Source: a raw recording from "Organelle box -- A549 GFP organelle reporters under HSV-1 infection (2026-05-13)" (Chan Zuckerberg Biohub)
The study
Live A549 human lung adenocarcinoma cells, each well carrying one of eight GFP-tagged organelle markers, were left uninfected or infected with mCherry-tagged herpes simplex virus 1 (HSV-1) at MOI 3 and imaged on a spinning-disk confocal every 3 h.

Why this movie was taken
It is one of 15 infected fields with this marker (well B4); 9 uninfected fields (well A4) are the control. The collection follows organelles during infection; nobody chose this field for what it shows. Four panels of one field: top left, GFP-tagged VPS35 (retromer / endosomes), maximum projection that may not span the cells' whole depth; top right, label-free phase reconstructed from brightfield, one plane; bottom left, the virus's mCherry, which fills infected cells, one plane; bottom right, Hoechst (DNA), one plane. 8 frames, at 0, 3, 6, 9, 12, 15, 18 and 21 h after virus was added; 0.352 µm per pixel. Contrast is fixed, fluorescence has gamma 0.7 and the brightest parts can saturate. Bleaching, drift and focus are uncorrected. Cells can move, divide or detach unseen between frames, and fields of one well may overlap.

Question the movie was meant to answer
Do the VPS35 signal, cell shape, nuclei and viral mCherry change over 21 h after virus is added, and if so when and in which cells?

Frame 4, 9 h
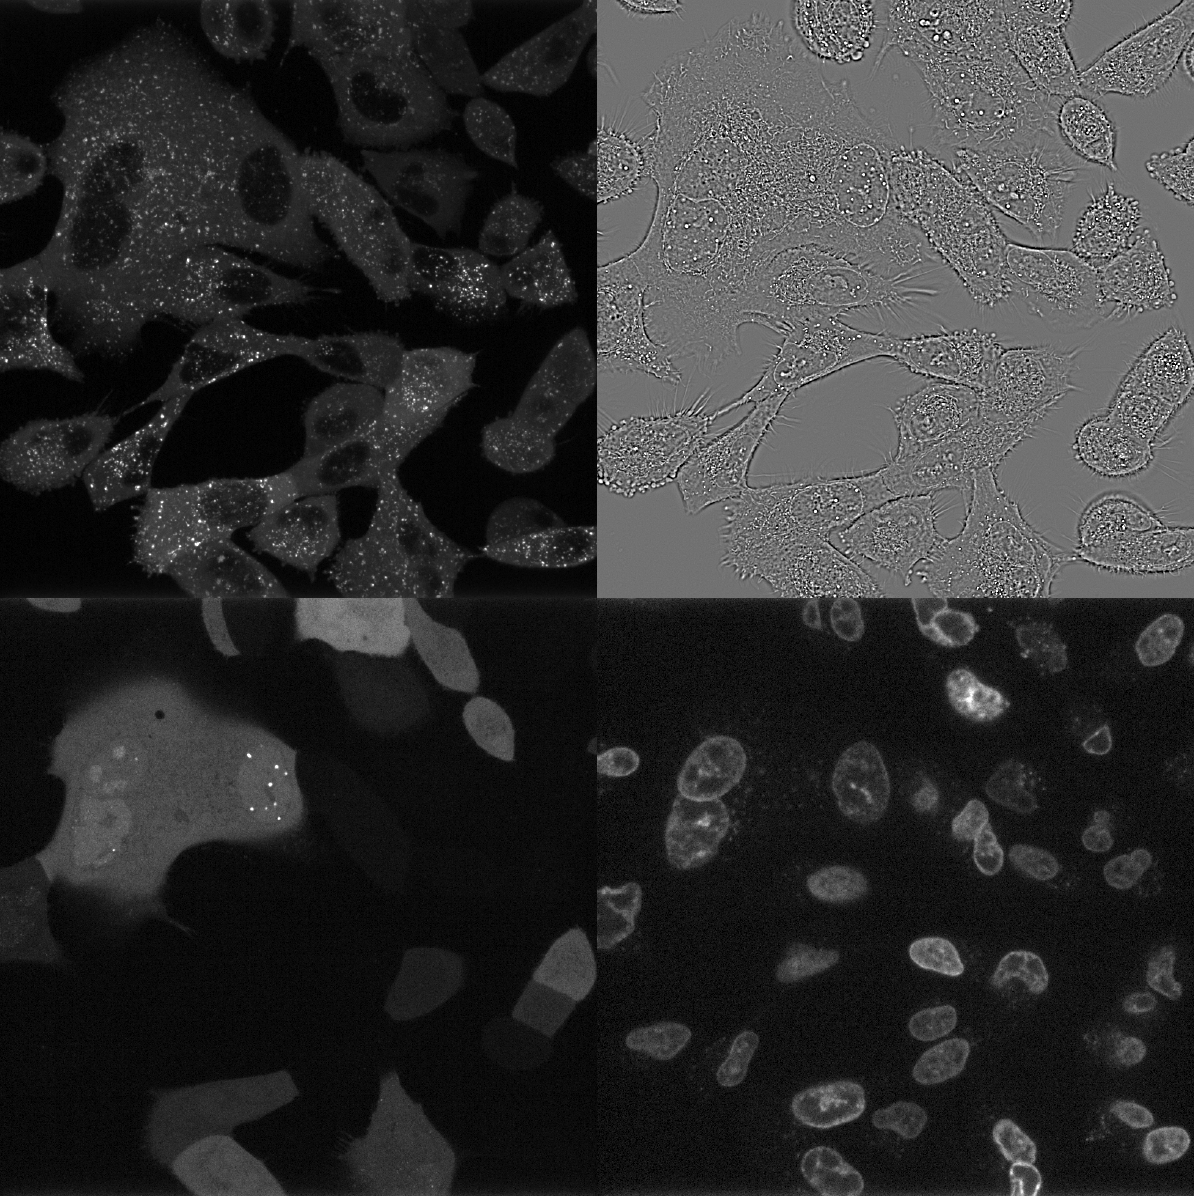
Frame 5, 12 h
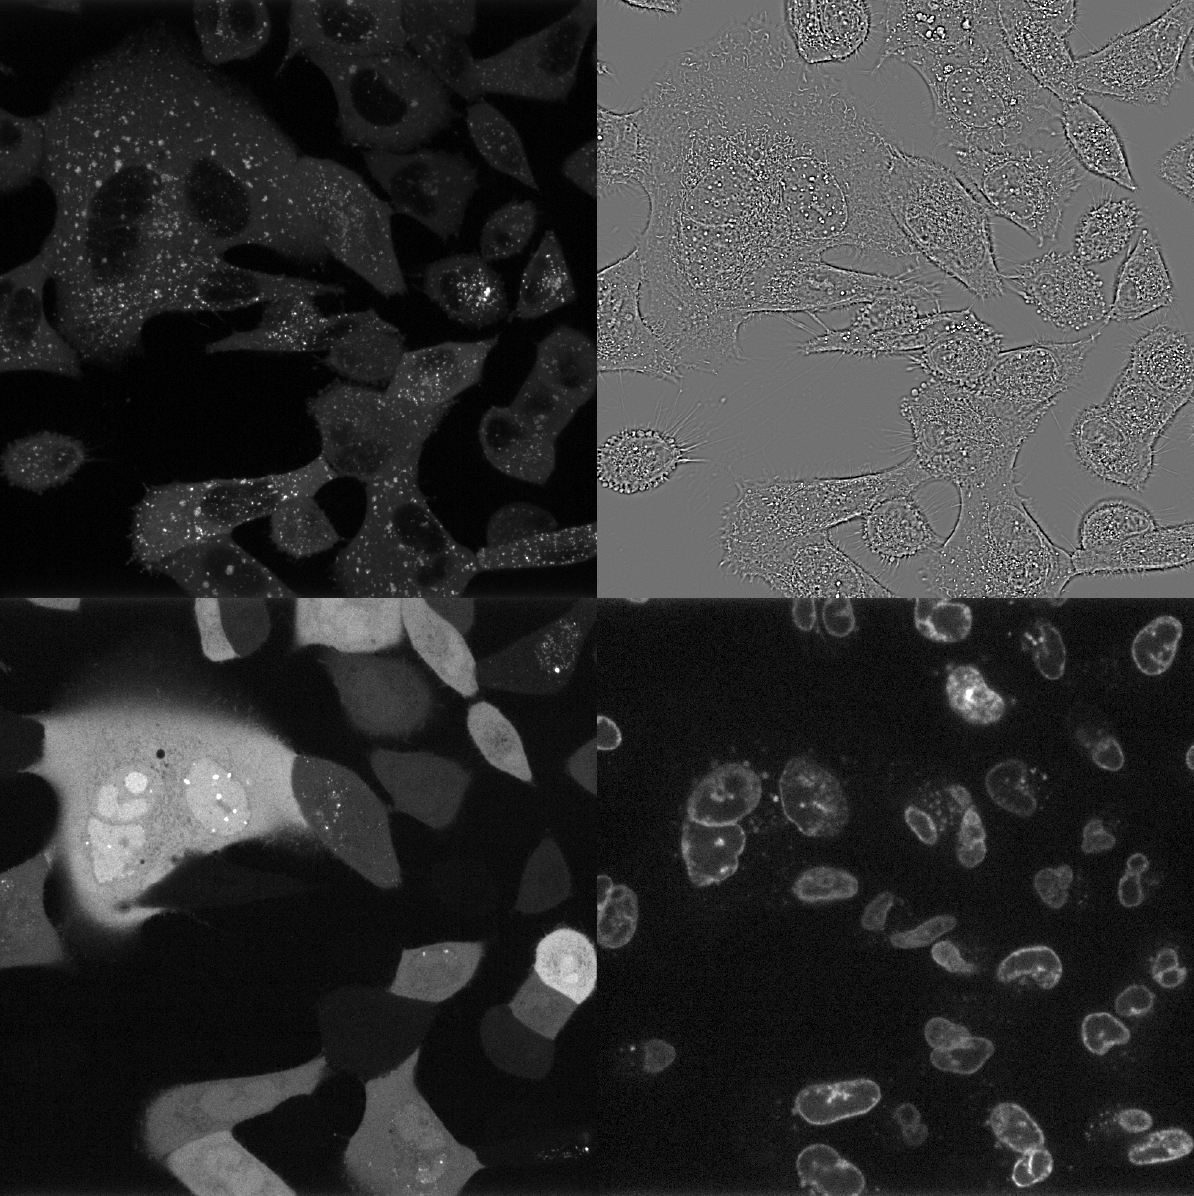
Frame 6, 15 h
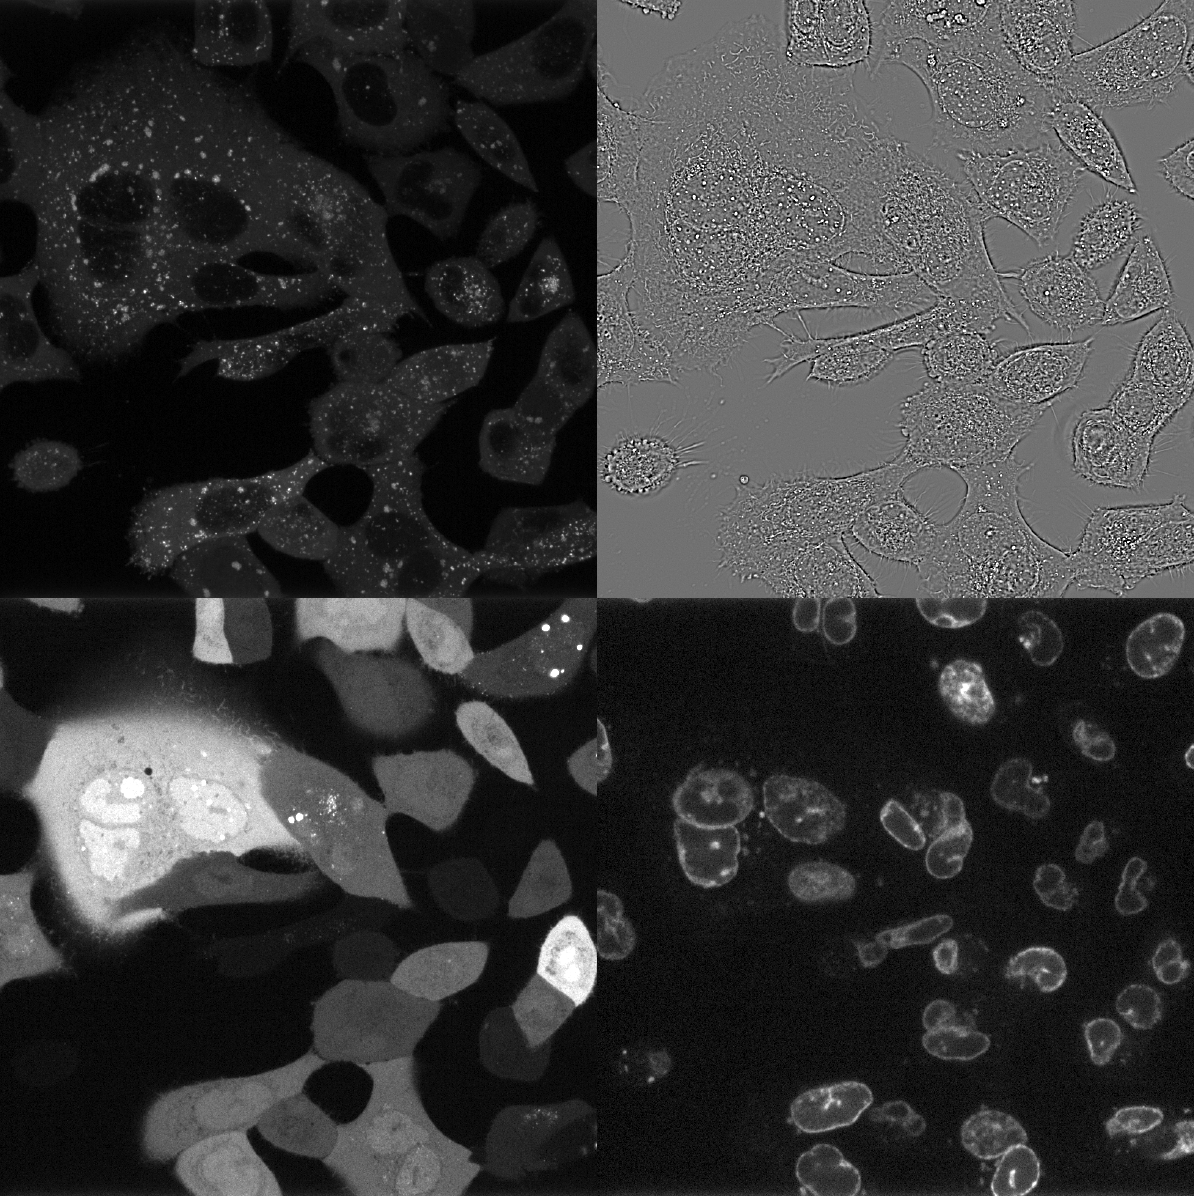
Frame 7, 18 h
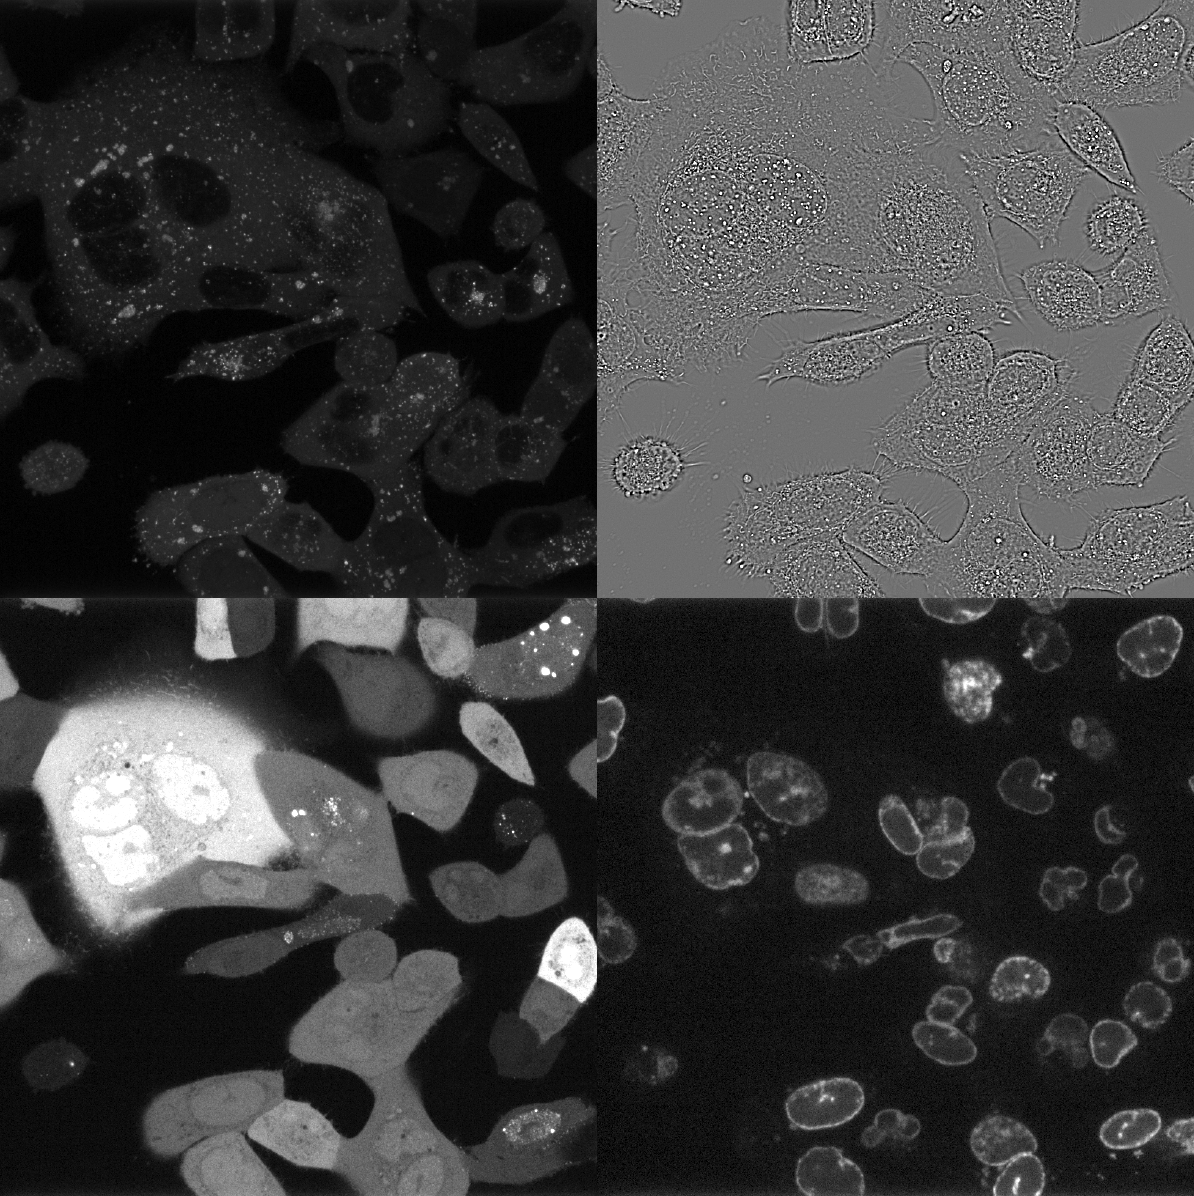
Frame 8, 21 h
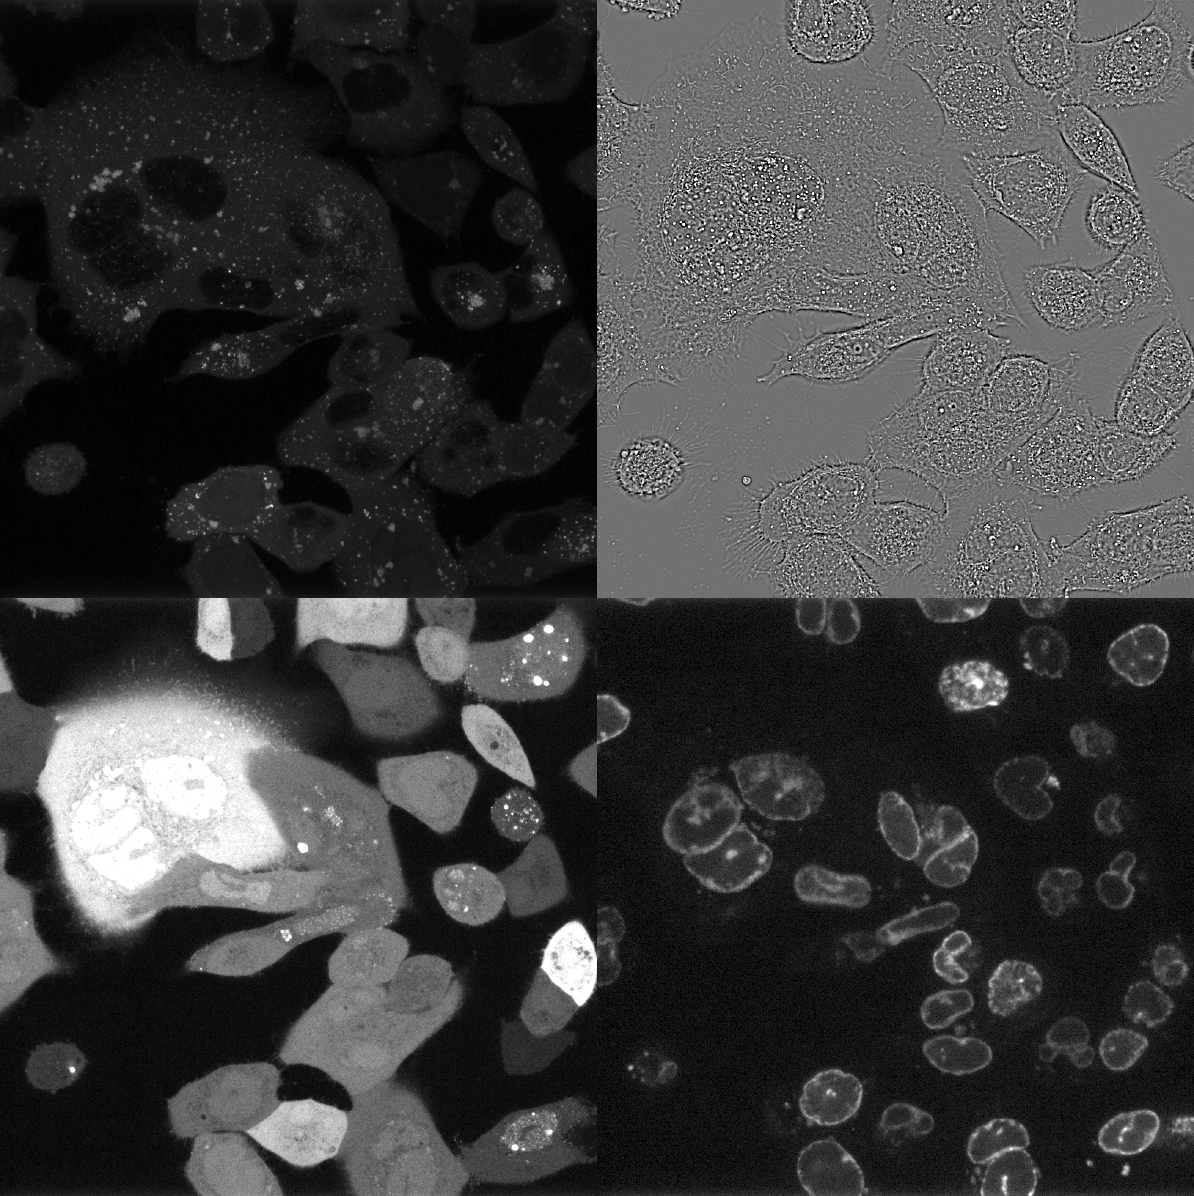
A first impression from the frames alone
Two multinucleated infected bodies stay unfused in contact after an early fusion window. The clear fusions appear between 6 and 9 h, with one probable further fusion by 12 h. Afterwards the syncytium and its right-hand neighbour, itself apparently a product of fusion, keep a sharp mCherry step to 21 h, and the spindle-shaped cell alongside also stays distinct. Both sides express viral mCherry. In other work, infected cells can lose surface receptor through gD, which would limit later fusion between infected cells. That mechanism is a guess here.

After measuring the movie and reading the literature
Infected cells stay unfused beside brighter neighbours
In herpes-infected lung cells, the seven mergers we found all joined cells that still showed little or no viral reporter, while 24 hand-picked neighbouring pairs with at least one bright cell, including two multinucleated bodies, kept a visible border up to 21 hours.

The tests that would settle this, photobleaching, a membrane marker and receptor staining, do not exist in the data, and one test I could run went against my first reading. What follows is descriptive.

Herpes simplex virus can fuse an infected cell with its neighbours. The first reader saw early fusions, then two multinucleated bodies staying unfused side by side. That holds. Three cells separate at 6 h share one evenly filled body at 9 h. Its right-hand neighbour forms in the same interval from three nearly reporter-negative cells. From 9 to 21 h, viral mCherry drops sharply between the two in 5 of 5 frames, 10-fold at first and then 2.2- to 4-fold, over 2-4 µm. Saturation is too sparse to make the edge; mCherry is a single plane, not a projection, so projection cannot either, though overlap in depth is not fully excluded. Because mCherry evened out across the first syncytium within 3 h, closed membranes are a strong inference. GFP shows no step and does not help. The spindle cell's border with the right body is unclear late.

The border is ordinary: 24 of 24 hand-picked pairs in four fields still show one at 21 h. They were picked with the outcome known, so this is no rate, and in eight pairs brightness converged within 1.35-fold, leaving a seam judged by eye.

The "early window" is loose. One body forms at 9-12 h and one in B_4_10 at 12-15 h. In 7 of 7 fusion groups all partners were dim beforehand. I first thought one dim partner was enough; but 6 of 24 pairs joined a dim cell to a bright one at 12 h, and none of the 6 fused. Either bright cells lose the ability to fuse, or fusion is simply rare. The dim/bright contrast is partly built in, because a visible step needs a bright cell, and dim pairs that never fused were not counted.

The proposed cause, receptor loss through gD, is untested. It is known in keratinocytes (PMC10950026), but receptor loss confined to expressing cells predicts that dim neighbours remain targets, which 0 of 6 supported. PMC5962101, the nearest paper opened, reports conditions in which infected cells appear to prefer infected partners, again against a universal block. What is left as new is only the tracking of individual borders in this cell line.

All of this is one well, with 3 h spacing, possibly overlapping fields and unscored controls. I regard it as a new case of a known kind, with rare fusion the likeliest account. Blinded scoring of every contact in all 15 fields should come first.

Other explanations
1. Fusion is rare throughout, and the early cluster is seven events during monolayer collapse. For: many contacts never fuse, including all 6 bright-dim pairs. About 50%; the most likely single account.
2. Selection and detection bias. Unfused pairs were picked because a brightness step was visible, which requires at least one bright cell; fusions were found from pooled nuclei. The dim/bright contrast is therefore partly built in, and equally bright fusions are hard to see. A real contributor, about 35% as the main source of that contrast (overlaps with rival 1). It does not remove the named border.
3. Overlap in depth in a single mCherry plane. Steps of 2-4 µm suit a steep or slightly oblique border and no additive band was seen; about 10%, and the bodies would still be unfused.
4. Fused but mCherry immobile. Against: diffuse signal evened out across the three-nucleus syncytium within one interval (150 vs 164). About 5%.
5. Pre-existing multinucleated cells. True of the B_4_6 body that had about four nuclei at 3 h, so that event counts only for the two cells that joined it. Not true of the main syncytium.

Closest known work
Nearest opened: PMC5962101 (passages). HSV-1 fusion is extensive only with salubrinal for wild type; fusion then rises with MOI, suggesting infected cells prefer infected partners, like gK syncytial mutants, while gB syncytial mutants prefer uninfected neighbours. Same subject; endpoint assays in Vero/BHK cells. It argues against a universal block between infected cells. Left as new: live tracking of individual borders with reporter level of each partner, in A549, descriptive only.
PMC10950026 (passages): gD made in infected keratinocytes removes surface nectin-1 (clustered at 4 h, undetectable at 8 h) and blocks superinfection. Source of the proposed mechanism; tests virus entry, not cell-cell fusion.
PMC4810564 (passages): superinfection exclusion in most cells by 2 h, gD-independent. Entry only.
PMC7767094 (passages): review; extent of HSV cell fusion varies with strain.
PMC13556964 (passages): review of syncytium-forming HSV-1; no match in passages read.
PMC9241892 (opening seen only): superinfection exclusion and virion trafficking.

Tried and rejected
Claim that a single dim partner permits fusion: rejected, 0 of 6 bright-dim pairs fused after 12 h; the named syncytium also touched the right body at 9 h when it was only about 10x10^-3 above background, without fusing. Single line profiles: misplaced in late frames, spurious 11-15 µm widths; replaced by row-by-row fits. GFP as an independent mixing marker: uninformative. First hand-sampled pair table: some 21 h sites off target; replaced by 24 overlay-checked pairs. In that table 21 h levels fell within 1.35-fold in 8 of 24 pairs, lowest 1.06, so for those the border rests on a seam seen by eye, not a brightness step; five of the eight were inspected closely (main lower bodies, two B_4_11 pairs, B_4_10 lower pair). Candidate late fusions examined and rejected where seams persisted or order inverted. Not done: blinded scoring, segmentation, a full contact denominator, scoring of controls, 11 of 15 infected fields.

